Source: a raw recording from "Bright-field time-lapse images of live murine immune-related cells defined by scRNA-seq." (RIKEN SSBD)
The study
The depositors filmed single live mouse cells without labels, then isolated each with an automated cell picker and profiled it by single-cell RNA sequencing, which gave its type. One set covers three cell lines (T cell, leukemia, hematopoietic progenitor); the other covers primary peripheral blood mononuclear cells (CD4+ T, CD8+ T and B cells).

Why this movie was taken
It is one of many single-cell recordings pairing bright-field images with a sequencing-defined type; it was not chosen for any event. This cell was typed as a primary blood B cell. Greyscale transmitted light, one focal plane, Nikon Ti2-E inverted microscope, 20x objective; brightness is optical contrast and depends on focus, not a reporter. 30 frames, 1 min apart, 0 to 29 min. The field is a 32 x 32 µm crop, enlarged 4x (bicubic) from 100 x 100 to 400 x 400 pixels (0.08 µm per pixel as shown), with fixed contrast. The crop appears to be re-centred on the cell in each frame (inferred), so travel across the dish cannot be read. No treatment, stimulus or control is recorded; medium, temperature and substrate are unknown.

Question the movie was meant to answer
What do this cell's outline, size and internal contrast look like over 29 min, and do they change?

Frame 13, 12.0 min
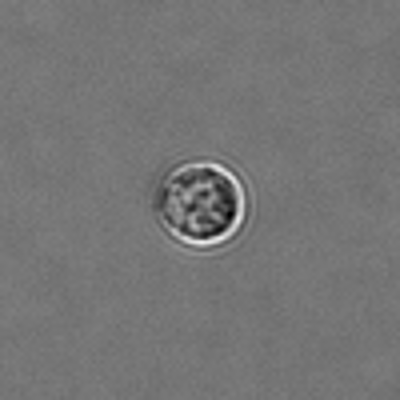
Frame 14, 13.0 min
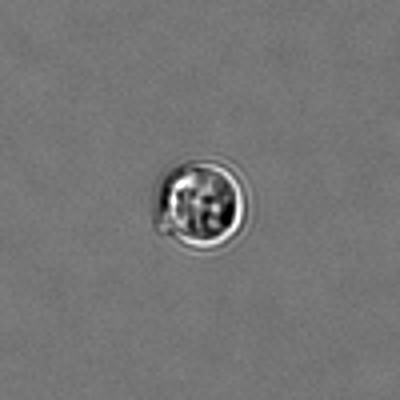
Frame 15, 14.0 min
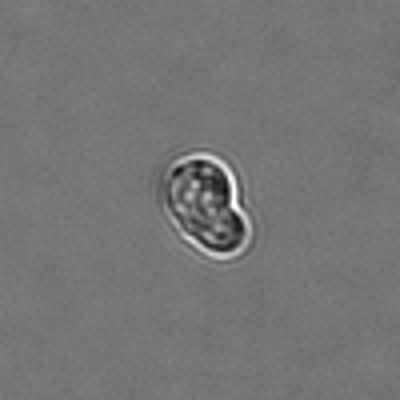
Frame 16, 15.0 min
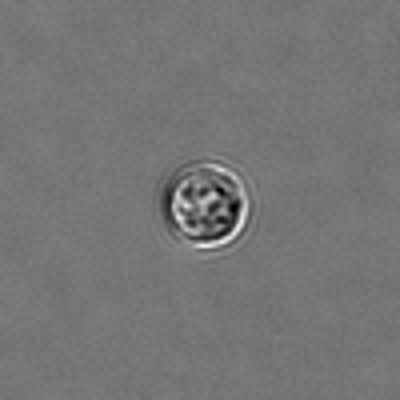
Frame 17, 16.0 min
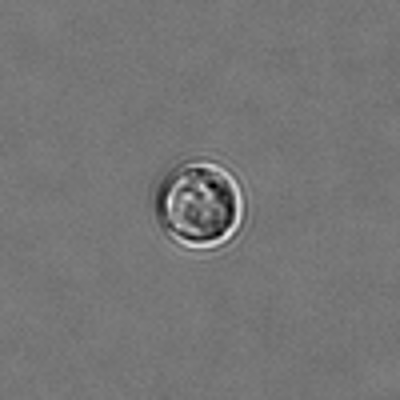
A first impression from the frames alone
A round blood B cell becomes a notched, two-lobed body and is round again, all within two minutes. Frames: at 13 min the body is round with a crescent and knob on one side. At 14 min it is about 8 µm long, with a broad granular second lobe, a one-sided notch and a nearly straight opposite flank. At 15 min it is a circle of the earlier size. Known: lymphocytes polarise by local cortical weakening with myosin contraction elsewhere, and their nuclei are deformable. Inference: this may be an abortive polarisation or a large blebbing event that carried granular contents with it. Stable polarity would last longer, and a fresh bleb should look clear. Because the nucleus nearly fills such a cell, it was probably squeezed or displaced and recovered within a minute. No stimulus is recorded, and the background does not predict this in a resting cell.

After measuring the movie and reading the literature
Blood B cell briefly becomes two-lobed, then rounds
In 1 of its 30 frames, a round mouse blood B cell appears as a longer, notched, two-lobed body and is round again a minute later, which resembles the brief crawling-type shape changes that lymphocytes are known to make, though its cause was not tested.

The cause was not tested. No actin, myosin or DNA label, inhibitor, depth or faster sampling exists in these movies, so contraction and nuclear squeezing remain inference.

What is seen: in 1 of 30 frames of one blood B cell, at 14 min, a round cell is a longer body with two broad lobes, one concave and one straight flank. It is round a minute before and a minute after. Its aspect ratio is 1.45 at original camera resolution, while the other 29 frames reach at most 1.11. Its narrowest width falls below that of every other frame under the tighter outline, 6.09 against 6.20-6.80 µm. Some measurements did not help: solidity and notch depth do not single the frame out, the strictest threshold also flags a round-looking frame, and the 0.5 µm notch is near pixel size. The notch is mainly a visual finding.

The best reading is one live lymphocyte briefly changing shape as crawling lymphocytes do. A passing second object is unlikely: nine simple synthetic overlays all left a body wider than the real one, and the rim is continuous. A permanently two-lobed cell seen end-on would have to look narrower than the round views do. Enlargement, duplication and brightness shifts do not explain it. A one-frame jump of the crop to another cell cannot be excluded without the full field.

In the five other movies, three show marked elongation or lobing: 1 of 3 B cells and 2 of 2 CD8 T cells. An isolated one-frame event by the same rule occurs in only 1 of 5, B cell plate6_88 frame 25, whose outline differs; that cell then lobes repeatedly. The notched outline resembles CD8 T cell plate4_52 at frame 27, in a two-frame episode. Two B cells remain round apart from small knobs. So it is not unique to this cell or to B cells in this sample, but six cells cannot give a frequency.

The first reader's interpretation is partly supported. A short polarisation or a large bulge both fit. The nucleus cannot be followed: interior texture shows no match from minute to minute, though the matcher recovers a synthetic in-plane rotation. The inner lobe is as grainy as the body, its tip is not.

Such switching is known. Cultured human leukaemic B cells move between round and irregular forms in under 20 s (PMC3995717), and 10-38% polarise spontaneously (PMC7010256). The record is silent and no source paper was found. What is left as new is small: a similar event in a normal mouse blood B cell, for which my limited search found no direct report.

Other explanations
1. A distinct large bleb carrying cytoplasm, about 12%. For: preceding knobs, darker smooth tip. Against: lobe 4.5-5.4 µm wide with no neck on one flank, and the main body narrows.
2. A second cell or particle passing over or under, about 4%. For: one frame only. Against: the nine simple overlays tested stay wider than the real body; continuous rim; no neighbour in the crop before or after. The overlays add intensities and are not a full optical model.
3. A permanently two-lobed cell usually seen end-on, about 3%. Against: its minor axis is smaller than that of every round view at two thresholds, and 29 of 30 views would have to be end-on.
4. The crop jumping to another cell for one frame, about 3%. Against: similar size and steady background. It cannot be excluded without the full field.
5. Early damage, about 2%. Against: round with the same size for 15 more minutes.
6. Focus, enlargement or frame artefact, under 1%: the shape survives at original resolution; background steady, no duplicates. No frames were averaged or dropped (record). A single focal plane can hide depth, and 1-min sampling hides the onset and return.

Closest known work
Nearest: PMC3995717 (passages opened). Human chronic lymphocytic leukaemia B cells in culture switch between circular and irregular forms in under 20 s, one population in dynamic equilibrium, described as separate from the chemokine response. Same: reversible, sub-minute round/irregular switching in B-lineage cells. Left as new: only that a normal mouse blood B cell is caught doing something similar, with a one-sided notch.
PMC7010256 (passages opened): 10-38% of cultured leukaemic B cells polarise spontaneously. Differs: human leukaemic; no one-minute reversal in the passages read.
PMC9763939 (passages opened): two B-lymphoma lines protrude actively and oscillate on the spot, with nuclear oscillation. Differs: cell lines under agarose.
PMC7028084 (passages opened): Arp3-depleted mouse CD8 T cells form transient balloon-like blebs. Differs: cell type and knockdown.
PMC12148041 (passages opened): fly fat body cells elongate and round repeatedly; belt-like actin squeezing makes the rest bulge. Similar shape logic; different animal and cell.

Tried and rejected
Solidity and notch depth as automatic detectors: came out against (frame 15 is not an outlier) because dim rims make false concavities in round frames; the rim trace leaked in several frames.
Strictest mask threshold: gives false isolated events in frames that look round, main 27 and plate6_88 15 and 18, so only the two lower thresholds are counted.
Following the nucleus by texture: no frame-to-frame match, although the matcher passes a synthetic in-plane control.
Overlay of a second object: nine synthetic cases did not reproduce the narrow body.
My earlier statements that this is common lymphocyte activity, and that plate4_17 is elongated in all 30 frames: withdrawn. Six cells were viewed, and plate4_17 is rounded at frame 4.
B-cell specificity: not supported; CD8 plate4_52 shows a similar two-frame episode.
Search for normal mouse B cells doing this: nothing direct, limited search.

